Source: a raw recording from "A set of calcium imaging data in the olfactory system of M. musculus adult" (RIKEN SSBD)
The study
The authors use in vivo two-photon GCaMP imaging in adult mice at several stages of the olfactory system (sensory neuron cell bodies, their axon terminals in glomeruli, and mitral/tufted cells) to compare activity during nasal airflow and during odors.

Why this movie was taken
It is one of a series of repeated trials at different airflow rates (files for 50, 100, 200 and 300 are listed, probably mL/min) in the field called posterior4. This is trial 2 at rate 200. The signal is from mitral/tufted cell dendrites in glomeruli; the GCaMP variant is not recorded. Both panels show the same 509 x 509 µm field (1.99 µm per pixel). Left: fluorescence in gray, fixed contrast. Right: dF/F against the 0-9 s mean; black no change, red to yellow to white increase, blue to cyan decrease. There are 104 frames, 0.429 s apart, 0.0 to 44.2 s, as a 3-frame running mean. Stimulus times are not recorded; airflow onset at about 13 s is only inferred from sampled trials of the series, and its end is not given. There is no motion or bleaching correction. Single sniffs are not resolved; fast flicker or banding may be aliasing.

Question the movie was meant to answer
Does calcium in mitral/tufted cell dendrites change during nasal airflow at this rate, and if so in which parts of the field, when, and in which direction?

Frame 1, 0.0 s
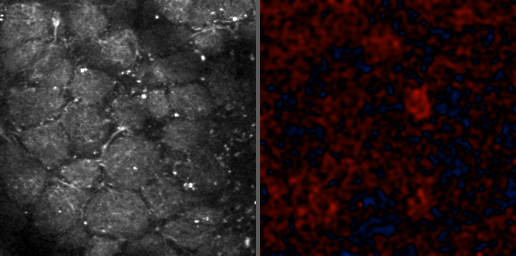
Mitral and tufted cells, the output neurons of the olfactory bulb, send apical dendrites into glomeruli, where the tufts receive glutamate from sensory axons. Each glomerulus collects axons from sensory neurons expressing the same odorant receptor, so its tufts form one input channel, shaped by periglomerular and short-axon cell inhibition. Here the GCaMP-filled tufts appear as some two dozen rounded, finely textured territories, separated by dim borders that probably hold juxtaglomerular cell bodies, which are unlabelled. Bright processes running between glomeruli are probably labelled dendrites.

GCaMP reports calcium entering tufts through synaptic receptors and voltage-gated channels. Other work shows that sensory neurons respond to air pressure as well as odorants [PMC8007577], and that airflow drives sensory axons in about half of glomeruli [PMC13116878]. Airflow alone could therefore excite some channels, while lateral inhibition or reduced tonic input could lower calcium in others. The trial tests this.

The tufts are now at rest. The whole field averages about 3% above its own baseline mean, too evenly spread to be a glomerular event and perhaps an effect of the start of imaging. One small glomerulus near the centre stands about 12% above its mean across its whole outline. That glomerulus-shaped difference suggests spontaneous or breathing-linked fluctuation shared by tufts of one glomerulus.

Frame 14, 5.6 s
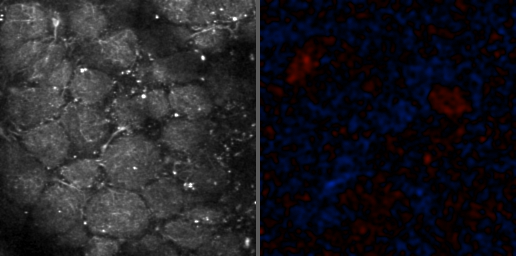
Before the inferred airflow onset, individual glomeruli already have small, brief calcium rises, each on its own schedule. The small central glomerulus returns to its mean by 1.7 s. A small glomerulus in the lower left then peaks about 8% above its mean at 1.7 s, together with the thick process nearby, and both are below their means by 3.9 s. Their joint time course, without measurable tissue shift, suggests the process is a dendrite feeding that tuft. The glomerulus to the lower right of the large lower-central one swings from about 7% above to 6% below its mean by 3 s. A mid-right glomerulus stays low from about 1.7 to 3.9 s, then rises by 5.6 s, while one in the upper left has been up since 4.7 s.

Because the changes follow glomerular outlines, tufts sharing one sensory input probably fluctuate together, through common input and local coupling. Their staggered timing argues against one synchronous breathing drive, although undersampled sniffing at different phases remains possible. The field as a whole declines by about 4% from its initial level before levelling off. This could include bleaching or settling of the indicator, so weak dips alone do not show inhibition.

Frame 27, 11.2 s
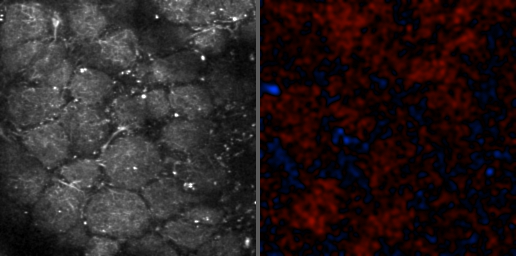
The tufts move from isolated glomerular fluctuations to a weak, broad rise before the inferred airflow onset. The upper-left glomerulus is back near its mean by 6.4 s, while the mid-right one stays about 5% up. Its small neighbour, the central glomerulus that was raised at the start, is below its mean at 6.4 s, near it at 7.3 s and low again at 8.6 s. The sharp border between them shows that adjacent channels can diverge. Lateral inhibition is possible, but independent input would look the same.

From 8.6 s the rise spreads through much of the field, which averages about 2.5% above baseline by 11.2 s, clearest in the upper field and a lower-left glomerulus, each near 8 to 9%. It crosses glomerular borders, suggesting shared neuropil signal or a change in breathing or arousal. A sideways or large focal movement is unlikely, because the tissue neither shifts nor loses fine detail in quiet glomeruli; two small spots that dim are therefore local changes, in fine dendrites or slightly displaced structures. This is not yet a clear airflow response, since repeats at this rate show a weaker rise at this time with a different pattern.

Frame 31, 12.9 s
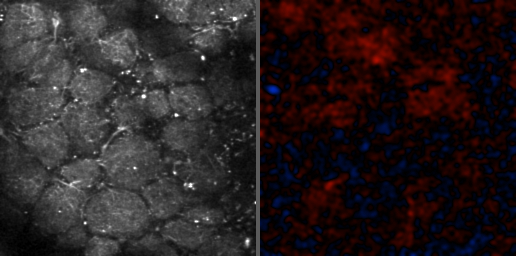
The broad rise in the tufts breaks up into a few glomerulus-sized patches, so activity is again diverging between channels just before the inferred airflow onset. The lower-left glomerulus is strongest around 11.6 s, about 10% above its mean, and then fades. Meanwhile the upper-centre glomerulus gains steadily from 12.0 s, and the small neighbour of the mid-right glomerulus climbs to about 8%, while the mid-right one stays only slightly raised, as before. The large central and lower glomeruli lose their weak rise and drift back to their means. These opposite trends fit channel-specific input better than one field-wide signal, although lateral inhibition could contribute to the quieting.

A process at the upper edge of the lower-left glomerulus stands out from 12.0 s and stays bright as the tuft fades. Slower calcium clearance in a thick dendrite would explain it; very local movement cannot be excluded, although the tissue as a whole does not shift. The faded fine dendrites mostly recover by 12.9 s. The changes are small and began before 13 s, so they are not attributable to airflow.

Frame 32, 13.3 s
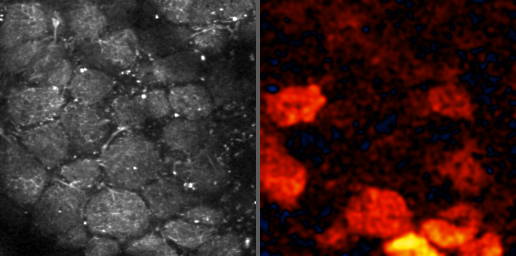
A subset of mitral/tufted tufts now switches on abruptly, the first change that looks like a response to airflow. Within one frame step, calcium rises in two left-edge glomeruli, the large lower-central one (each by about 25 to 30%) and a cluster along the lower right, strongest in a glomerulus at the bottom edge (about 70%); two right-hand glomeruli rise more weakly. Averaging over three frames blurs the exact onset.

Simultaneous onset in separated glomeruli points to a shared external drive, unlike the earlier staggered fluctuations. In repeats of this field the same glomeruli switch on in the same frame, so a spontaneous deep sniff is an unlikely cause. The sharp outlines argue against movement, as whole tufts brighten while the large central glomerulus and the lower-left one stay near baseline. Airflow probably excites sensory neurons unequally according to the receptor they express, so only some channels receive strong glutamate input; a trace odour carried in the air could do the same. Brighter patches inside active glomeruli may be more strongly driven tuft branches.

The earlier upper-centre rise has eased. The weak dips between active glomeruli are no larger than before and do not yet show inhibition.

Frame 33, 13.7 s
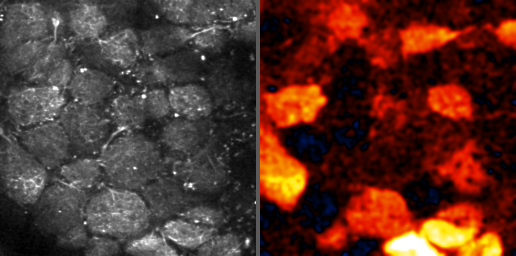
Airflow, if that is the stimulus, now appears to recruit more mitral/tufted channels and deepen the response in those already active. A top-centre glomerulus, a wedge-shaped upper-right one and another at its far edge rise within one frame, while calcium climbs further in the lower left-edge glomerulus and lower-right cluster. A process leading from the tip of the wedge brightens too, probably a dendrite loaded by the same activity.

The newcomers may not truly lag: all lie near the top, so if the slow scan runs downward, a common onset midway through a frame would reach them only in the next one. Averaging also stretches the climb. The large lower-central glomerulus, however, barely gains, suggesting briefer or weaker drive than its neighbours.

Several quiet territories beside active ones on the left and in the lower field now dip more coherently below baseline. This fits early lateral inhibition, but reduced sensory input or a focus shift remain possible while the dips are so small.

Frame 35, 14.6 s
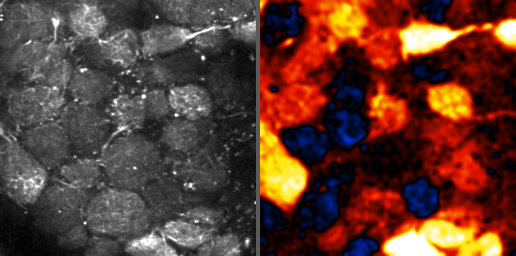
The mitral/tufted channels now separate into sustained, transient and suppressed groups. Calcium keeps climbing in the upper-right wedge, its attached process, the far-edge glomerulus, and the mid-right and top-centre ones, which both reach about 70%. A central glomerulus beside the mid-right glomerulus's small neighbour joins clearly at 14.2 s, and the upper-centre and upper-left ones gain 25 to 30%. The lower left-edge glomerulus and lower-right cluster stay high, suggesting continuing sensory drive.

The large lower-central and upper left-edge glomeruli instead hold until 14.2 s, then fall by 14.6 s. In a three-frame mean, a burst of one or two frames would give such a plateau and drop, so their input was probably brief, or adapting receptors or inhibition cut it short.

The dips deepen into whole-glomerulus shapes of about 6 to 11%, clearest in the one between the lower-central glomerulus and the lower-right cluster and in the left-hand neighbour of the bottom-edge glomerulus. Their outlines weaken the focus-shift explanation and favour real suppression, probably through periglomerular and short-axon cells, although lost tonic sensory input remains possible. The large central glomerulus stays near baseline, so the suppression is selective.

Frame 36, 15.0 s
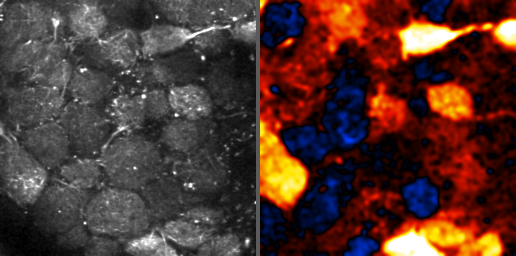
The mitral/tufted response narrows to its strongest channels as weaker ones lose calcium. The broad, weak rise across the left-hand glomeruli falls most of the way back to baseline. The top-centre glomerulus and the central one that joined it also fade, and the lower-right cluster falls by up to half. Within that cluster only the bottom-edge glomerulus still looks maximal, but it is off the top of the dF/F scale; its raw fluorescence has already dropped about a sixth since 14.2 s. The wedge and far-edge glomerulus are also off scale, and their raw signal is at its peak. Drive to the weaker channels has probably waned, through a breathing phase, receptor adaptation or inhibition, while strong input keeps the others loaded.

The suppressed group fills in more than it deepens: the two neighbouring left-centre glomeruli become more uniformly negative, and the lower-left one more coherent. Sustained lateral inhibition fits, but loss of the shared weak rise would also uncover dips. The small neighbour of the mid-right glomerulus slips just below its mean too, though it did so before airflow, so its dip is weak evidence of a response.

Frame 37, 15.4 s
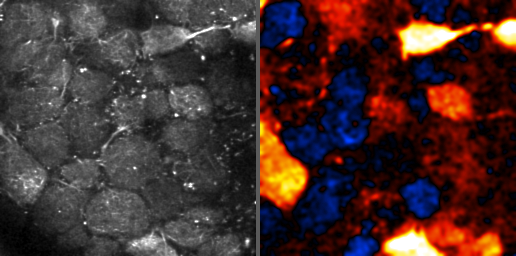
The weaker mitral/tufted channels keep losing calcium while the strongest stay heavily loaded, so the response is contracting rather than recruiting. The top-centre, central and mid-right glomeruli all fade within their own outlines, as does the lower-right cluster outside its bottom-edge glomerulus, and the left-hand rise now sits close to baseline. Their drive has probably fallen or stopped, with GCaMP unbinding slowing the visible decline. The strong channels are easing too: the lower left-edge glomerulus has lost about a third of its peak, from 94% to 65%, and the raw fluorescence of the bottom-edge glomerulus has also fallen by nearly a third, although it and much of the wedge and far-edge glomerulus still exceed the dF/F scale.

The suppressed left-centre pair becomes more continuous, but its lowest parts barely deepen as neighbours fade. A shared signal draining from the whole field should have pulled them down too, so this modestly favours channel-specific suppression already near a steady level, without separating inhibition from lost tonic input.

A thin process left of that pair stays slightly raised as the tissue around it fades, suggesting slower calcium clearance in a dendrite, or slight movement.

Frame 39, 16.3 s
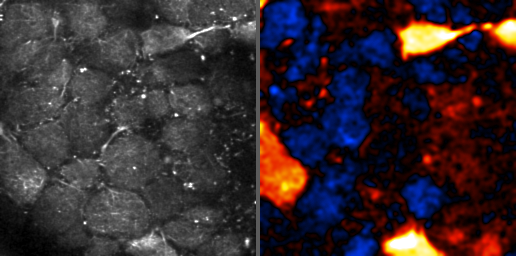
The mitral/tufted response has shrunk to four strongly loaded channels, while calcium falls below baseline in more of their neighbours. The mid-right glomerulus loses most of its signal over two frames, and the top-centre one and the weaker lower-right cluster fade too. This stepwise loss fits calcium clearance and GCaMP unbinding after drive has largely stopped. The lower left-edge glomerulus also slips, and the raw signal of the wedge and far-edge glomerulus is about a fifth below its peak, so even strong input is easing or adapting.

The upper-centre and upper-left glomeruli change sign: both were excited by about 30% at 14.6 s, and by 16.3 s they lie 7 to 10% below baseline. The glomerulus at the upper-left corner dips more strongly, by about 13%, without having been clearly excited. Lateral or within-glomerulus inhibition outlasting excitation could explain the reversals, as could a drop in tonic input after the response. A uniform downward drift is unlikely, since the older left-centre dips barely deepen and much right-hand tissue stays weakly raised.

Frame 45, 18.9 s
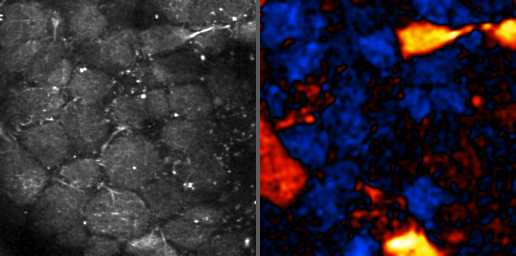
The four strongly loaded mitral/tufted channels now decline at different rates. Since 16.3 s, calcium falls by nearly half in the lower left-edge glomerulus (49 to 26%), by about 40% in the wedge, and by about a third in the far-edge glomerulus; the bottom-edge glomerulus falls least, by about a quarter or somewhat more because its peak is off scale. Weakening or adapting input probably explains this; residual drive and slow GCaMP unbinding would both keep tufts above baseline.

The mid-right glomerulus loses its weak rise, crosses below baseline by 17.6 s and reaches about -10%, joining its small neighbour. Like the upper-centre and upper-left ones, it goes from excitation to suppression, fitting delayed inhibition or a post-response drop in input. Of the left-centre pair, the inner glomerulus softens while the outer one deepens slightly, so uniform bleaching or dimming cannot explain the dips.

The lower-central glomerulus brightens again from 16.7 s, peaks near 12% at 17.6 s, then eases. Unlike its first, whole-glomerulus response, this rise follows branches. A few dendrites are probably re-excited, because similar small peaks occur at about this time in repeats and fine detail in quiet glomeruli does not change, as a focus shift would require.

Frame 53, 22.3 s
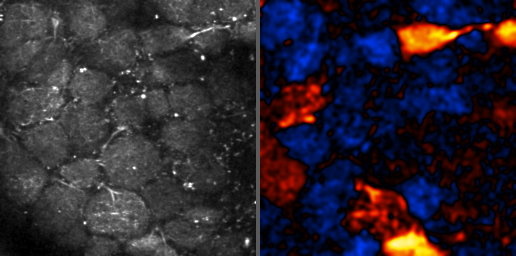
Mitral/tufted channels that responded only briefly at onset are active again, now as repeated waves rather than a steady response. The lower-central glomerulus climbs from 5% at 18.9 s to about 22% at 20.6 s, falls by half by 21.9 s and turns up again by 22.3 s. Its bottom-edge neighbour waxes and wanes nearly in step, from 94 to 103%, down to 69%, then back to 82%, and the wedge swells briefly near 20.6 s. The upper left-edge glomerulus moves out of step, faint at 21.0 s and clear by 21.9 s. Shared but phase-shifted excitation fits this better than a field-wide focus shift. In repeats at this rate the lower-central waves return at nearly the same times, so they belong to the airflow response rather than to random intrinsic bursts. Breathing or pulsatile flow sampled too slowly could set their apparent rhythm.

The lower-central rise favours branches but now spans the tuft and includes the forked process at its upper edge, as real re-excitation would.

The lower left-edge glomerulus falls steadily to about 12%, consistent with waning or adapting drive. Neighbouring dips persist without clearly deepening during either burst, so these bursts add no visible lateral inhibition.

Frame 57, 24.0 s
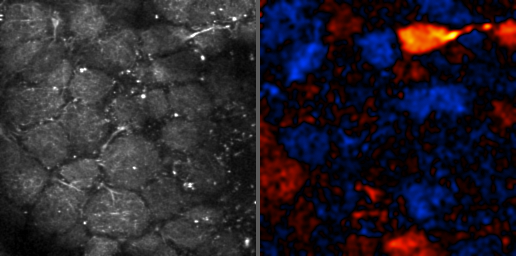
Excitatory drive to several separated mitral/tufted channels now falls together, suggesting that airflow has stopped. The upper left-edge glomerulus fades first, from about 22.7 s. The lower-central tuft has a last peak at 22.7 s and loses it by 24.0 s, while the bottom-edge and far-edge glomeruli drop steeply, to 20% and 35%. That is roughly 10 s after the shared onset, a plausible stimulus length. In repeats at this rate these two glomeruli reach half their level within one frame of the same time, which a chance change in breathing would not produce. The wedge declines less, so its tufts may still be driven or be clearing a larger calcium load. The lower-central fork and cross-branches fade last, consistent with slower clearance.

Some suppressed channels recover too: the lower-left glomerulus climbs to baseline and part of the one beneath the wedge to about 11% above it. Release from inhibition or returning tonic input could explain this. A process beside the lower-left glomerulus recovers over the same interval, as a dendrite of a reviving channel would. Recovery is selective, since dips persist in the mid-right pair and beside the lower-central glomerulus.

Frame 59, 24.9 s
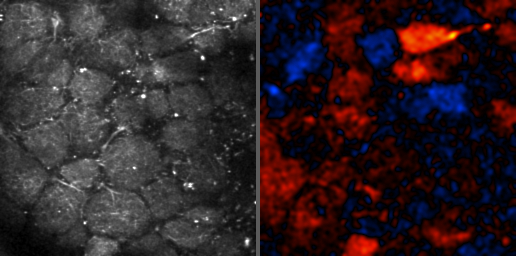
The mitral/tufted field is reorganising: onset-excited channels empty as suppressed ones gain calcium, which strengthens the case that airflow has ended. The bottom-edge and far-edge glomeruli lose most of their remaining rise by 24.5 s, too steeply for the earlier gradual waning. Over the same step the bottom-edge glomerulus's left-hand neighbour, until now the most deeply suppressed channel at about -16%, switches to +20% and reaches +28% by 24.9 s. The glomerulus beneath the wedge likewise climbs to about +35%. Both gains recur at this time in repeats, so they behave as off-responses, perhaps rebound after released inhibition; new sensory input as nasal flow changes would look the same. Off-responses to odour are known in juxtaglomerular cells and a few glomeruli [PMC3578271].

The left-centre dip and the one beside the lower-central glomerulus shrink to baseline, while two adjoining glomeruli near the centre become weakly positive. This broad part of the rise could include shared neuropil signal. However, the upper-centre, upper-left and mid-right dips remain, so recovery is channel-specific. The wedge falls by about a quarter, more slowly than the emptied channels, consistent with residual drive or slow calcium clearance.

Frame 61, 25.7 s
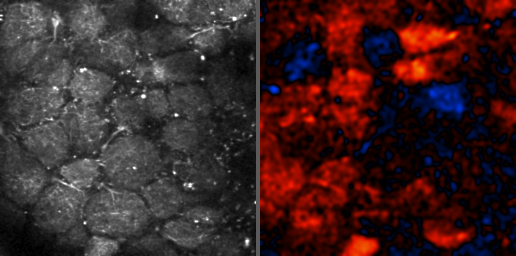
The suppressed left-hand mitral/tufted channels now overshoot baseline while the two early off-responders keep climbing, so the reorganisation continues beyond simple recovery. The glomerulus beneath the wedge and the left-hand neighbour of the bottom-edge one reach about 40%, the strongest rises in the field. The left-centre glomeruli become weakly positive (5 to 9%), the column above them reaches about 20%, and the left-edge and lower-left territories strengthen too. Rebound after released inhibition or returning sensory input could drive this. The rise also spreads across glomerular borders, so shared neuropil signal or changed breathing probably adds to it. Even so, its pattern is nearly the same in repeats, which favours a stimulus-linked after-response over random drift.

The wedge declines gently, by a few percent over 24.9 to 25.7 s, as its attached process fades, consistent with drive ending and calcium clearing. A lower-right glomerulus from the onset-excited cluster regains some calcium instead. The upper-left and upper-centre dips shrink but keep their cores, and the mid-right dip hardly changes, showing that some suppression outlasts the broad rise.

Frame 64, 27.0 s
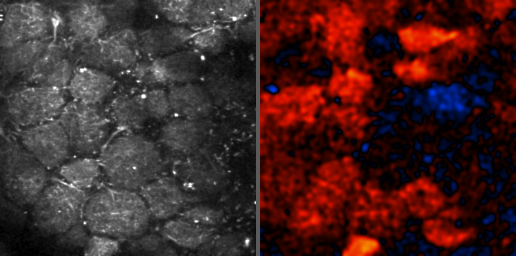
The mitral/tufted channels are now diverging rather than rising together, so channel-specific drive again shapes the activity. Calcium climbs further in the upper left-edge glomerulus, from 13 to 23%, and slightly in the column beside it, mostly by 26.6 s, while the left-centre glomeruli hold. Over the same steps, the left-edge territory farther down loses about 40% of its rise, while its lower-left neighbours hold. This opposition weakens a purely shared neuropil explanation.

The upper-left dip breaks up by 26.6 s and the upper-centre one nearly reaches baseline, consistent with release from inhibition or returning tonic input. The mid-right dip persists near -12% and broadens slightly, so suppression there is not fading at the same rate.

The off-response beneath the wedge passes its peak at 26.2 s, while the one beside the bottom-edge glomerulus peaks about now, near 45%. The wedge stays near 30%, suggesting residual or renewed drive. A lower-right glomerulus strengthens, and the lower-central tuft refills weakly. Without a matching burst across the original responders, this is not a second airflow onset; because repeats show much the same map, it is better read as a slow aftermath of the stimulus than as unrelated activity.

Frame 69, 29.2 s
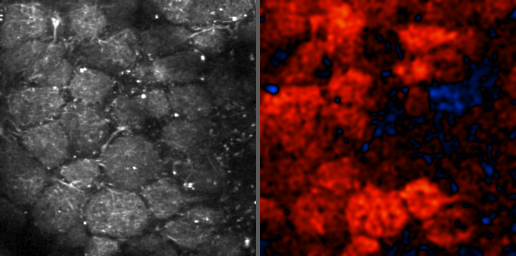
The lower-central mitral/tufted tuft refills in a slow climb, unlike its earlier brief bursts. Calcium rises from 14% at 27.0 s to 27% at 29.2 s, first along crossing branches, then across the whole tuft by 28.3 s. The adjoining glomerulus toward the lower right, suppressed during the main response, rises with it from 16 to 29%. This paired climb follows the end of airflow and returns at similar times in repeats at this rate, so it is probably a delayed after-response. Rebound from inhibition, slow dendritic depolarisation or resumed breathing-linked input could drive it.

The off-response just below the tuft, in the left-hand neighbour of the bottom-edge glomerulus, halves from about 45% to 23%, and the lower-right glomerulus also fades. Lateral inhibition from the refilling tuft is possible, but waning drive with calcium clearance is enough.

The small neighbour of the mid-right glomerulus turns positive, to about 10%, from 27.9 s while the mid-right dip persists across a sharp border, so suppression there is channel-specific. The upper-centre dip returns slightly around 27.9 to 28.3 s, then nearly disappears, making its recovery fluctuating rather than a smooth release from inhibition.

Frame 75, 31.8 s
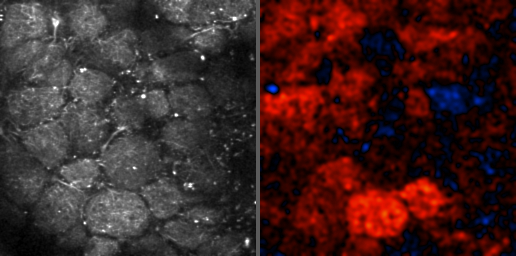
The mitral/tufted field is quieting around one sustained focus, the lower-central tuft and its neighbour toward the lower right. Both keep high calcium, the lower-central tuft at about 31% from 30.0 to 31.3 s and only slightly lower by 31.8 s. A plateau this long suggests continuing drive or repeated depolarisation rather than slow GCaMP unbinding alone. Mitral cells can burst on long-lasting depolarisations in slices [PMC5776129], but those last about a second, so a train of them would be needed. Because the plateau returns in repeats at this rate, it is probably an after-effect of airflow.

Elsewhere, the left-hand glomeruli, the wedge, the glomerulus beneath it, the lower-right one and the bottom-edge glomerulus's left-hand neighbour drift toward baseline, as expected if input wanes and calcium clears.

The upper-centre dip re-forms weakly from 30.5 s and is deepest at 30.9 s, as a central dip widens and the small neighbour of the mid-right glomerulus loses its rise. That neighbour then recovers to about 13% and the central dip shrinks, while the upper-centre dip largely remains. Fluctuating inhibition or tonic input could explain this. These dips lie away from the sustained tuft, and the large central glomerulus beside it stays near baseline, so local inhibition from that tuft is a weak explanation.

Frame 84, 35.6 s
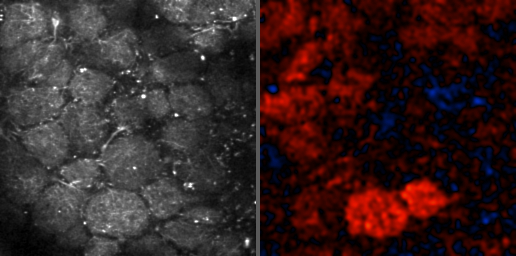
The mitral/tufted field keeps quieting, but single channels still rise on their own schedules. The lower-central tuft and its neighbour stay loaded throughout; the neighbour peaks near 30% at 34.3 s, while the lower-central tuft eases by about a quarter, from 29 to 22%. Because their courses differ, they are not simply one shared signal, although common input could still support both plateaus.

The outer left-centre glomerulus, one of those suppressed during airflow, brightens from about 8 to 15% by 33.9 s and eases by 35.6 s, and an elongated upper-left territory, also suppressed earlier, peaks near 22% around 34.3 s. Their outlines suggest brief local drive, as before airflow, against the slow fall of the left-edge band and the wedge region.

Suppression also shifts. The small neighbour of the mid-right glomerulus loses its rise and joins that dip by 33.5 s, then turns weakly positive again; the mid-right and upper-centre dips shrink and fragment as a central dip re-forms by 35.2 s. Fluctuating inhibition or tonic input could cause this, and because the dips change in opposite directions, bleaching alone cannot.

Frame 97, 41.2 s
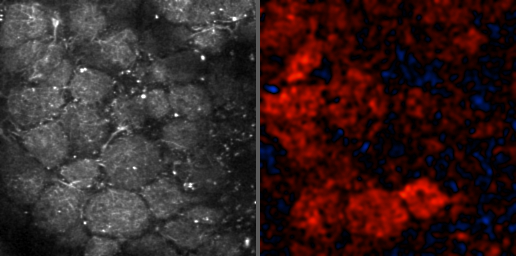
Activity in the mitral/tufted field is shifting between neighbouring glomeruli, with no new synchronous onset to suggest airflow has returned. The lower-central tuft's long plateau slowly runs down, consistent with waning drive. Its lower-right neighbour eases to about 18% by 38 to 41 s but partly recovers by 41.2 s, so the pair separates further. The lower-left glomerulus, on the lower-central tuft's other side, starts with a small bright patch, then fills across its outline between 39.5 and 41.2 s. Local excitatory coupling could recruit it, but the delay and the declining source make independent input just as likely.

The small neighbour of the mid-right glomerulus turns positive by 36.0 to 36.5 s and stays so, while the mid-right dip itself widens until about 37.3 s, so these adjoining channels again move in opposite directions. The mid-right and central dips then largely dissolve by 40.3 to 41.2 s. The upper-centre glomerulus is at or slightly above baseline; the weak dip that remains lies over its edge and the glomerulus beneath the wedge, whose off-response has ended. Suppression is therefore reversible and set channel by channel, through fluctuating inhibition or tonic input; so late after airflow, these changes need not be part of its response.

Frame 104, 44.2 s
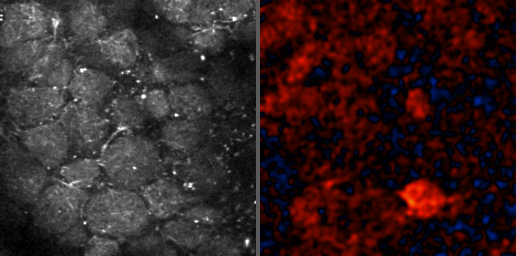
The last active mitral/tufted channels separate: the lower-central tuft nearly empties while its lower-right neighbour reloads. The lower-central tuft falls from 16% at 41.2 s to 6%, fastest between 42.1 and 43.3 s, and the lower-left glomerulus on its other side loses about a third of its rise by 43.8 s. The lower-right neighbour climbs to 29%, its strongest in this interval, at 44.2 s. Its opposite course shows that it now has its own drive; it could be inhibiting the emptying tuft, but waning input would suffice. A process above the fading pair stays bright, as slow dendritic clearance or slight movement would allow.

The small neighbour of the mid-right glomerulus, already positive, strengthens to 19% at 43.3 s and eases slightly by 44.2 s, while weak dips surround it, again respecting a glomerular border.

Over this trial, the abrupt, selective rise near 13.3 s, the dips that follow it and the drops and off-responses near 24 s fit an airflow response, and repeats of this field show the same sequence. The weak fluctuations before airflow are not shared between repeats, so they are spontaneous, and the latest small events probably are too.

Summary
Mitral and tufted cells send dendritic tufts into glomeruli, each an input channel fed by sensory neurons sharing one receptor and shaped by local inhibition. Before about 13 s, single glomeruli fluctuated weakly on their own schedules, with a broad, small rise around 8.6–12 s. At 13.3–13.7 s, many separated tufts gained calcium within about two frames; the slight lag of the upper ones follows the scan. By 14.6 s the response had split. Some channels fell within a second, while the wedge, far-edge, bottom-edge and lower left-edge glomeruli stayed loaded, declining at different rates. Others dipped 8 to 19% below baseline, some after first being excited. The lower-central tuft fired repeated smaller waves at about 17.6, 20.6 and 22.7 s. Around 23.6–24.9 s the sustained channels dropped, and several suppressed ones rebounded above baseline within about a second. A slower aftermath followed: the lower-central tuft and its lower-right neighbour climbed to a plateau near 30 s. The tuft ran down to 6% by 44 s, while its neighbour reloaded.

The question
Yes, for this field and rate. Dendritic calcium changes in both directions, by glomerulus. Left-edge, lower-central, lower-right, upper-right, top-centre and mid-right channels rise at 13.3–13.7 s; at 18.9 s four remain strongly loaded while many neighbours lie about 10% below baseline. Three other trials at this rate give nearly the same maps at onset and at 17–19 s (correlation 0.96 to 0.99), and the same timing of offset and rebound, whereas pre-airflow patterns are not shared. Chance breathing or random focus drift therefore cannot explain the main rises or dips. A stimulus-locked tissue shift of about 0.6 µm does occur from about 16 s, but it persists after the dips recover. Stimulus times are still unrecorded, so airflow from about 13.3 to 23.5 s is inferred. In one trial each, rate 50 leaves the bottom-edge channel only briefly active and the lower-central tuft sustained, while at 300 the lower-central tuft is slightly suppressed after onset; this suggests rate dependence but needs more trials.

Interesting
1. The mid-right, upper-centre and upper-left glomeruli switch sign, excited at 14.6 s but suppressed by 18.9 s, and the same in repeats. Delayed inhibition may outlast their input; lost tonic input is possible, although in anaesthetised rats blocking the olfactory nerve left spontaneous bulb firing unchanged [PMC3166066]. The reversal is clear, its cause uncertain. Imaging sensory terminals and tufts together, with and without local GABA receptor blockade, would separate them.

2. The lower-central tuft responds briefly at onset, in waves during airflow, and then in a long plateau after it, at similar times in each repeat. The timing is therefore set by the stimulus rather than by random intrinsic bursts. How a 10 s stimulus leaves a plateau of more than 10 s is unknown; rebound, dendritic depolarisation or altered breathing are guesses. Respiration recording and brief naris closure would test them.

3. The bottom-edge glomerulus's left-hand neighbour and the one beneath the wedge rise to about 40 to 45% soon after 24 s, having been suppressed. Their recurrence supports a true off-response, through rebound or new input. Varying airflow duration with deodorised air should shift the rise if it follows offset.

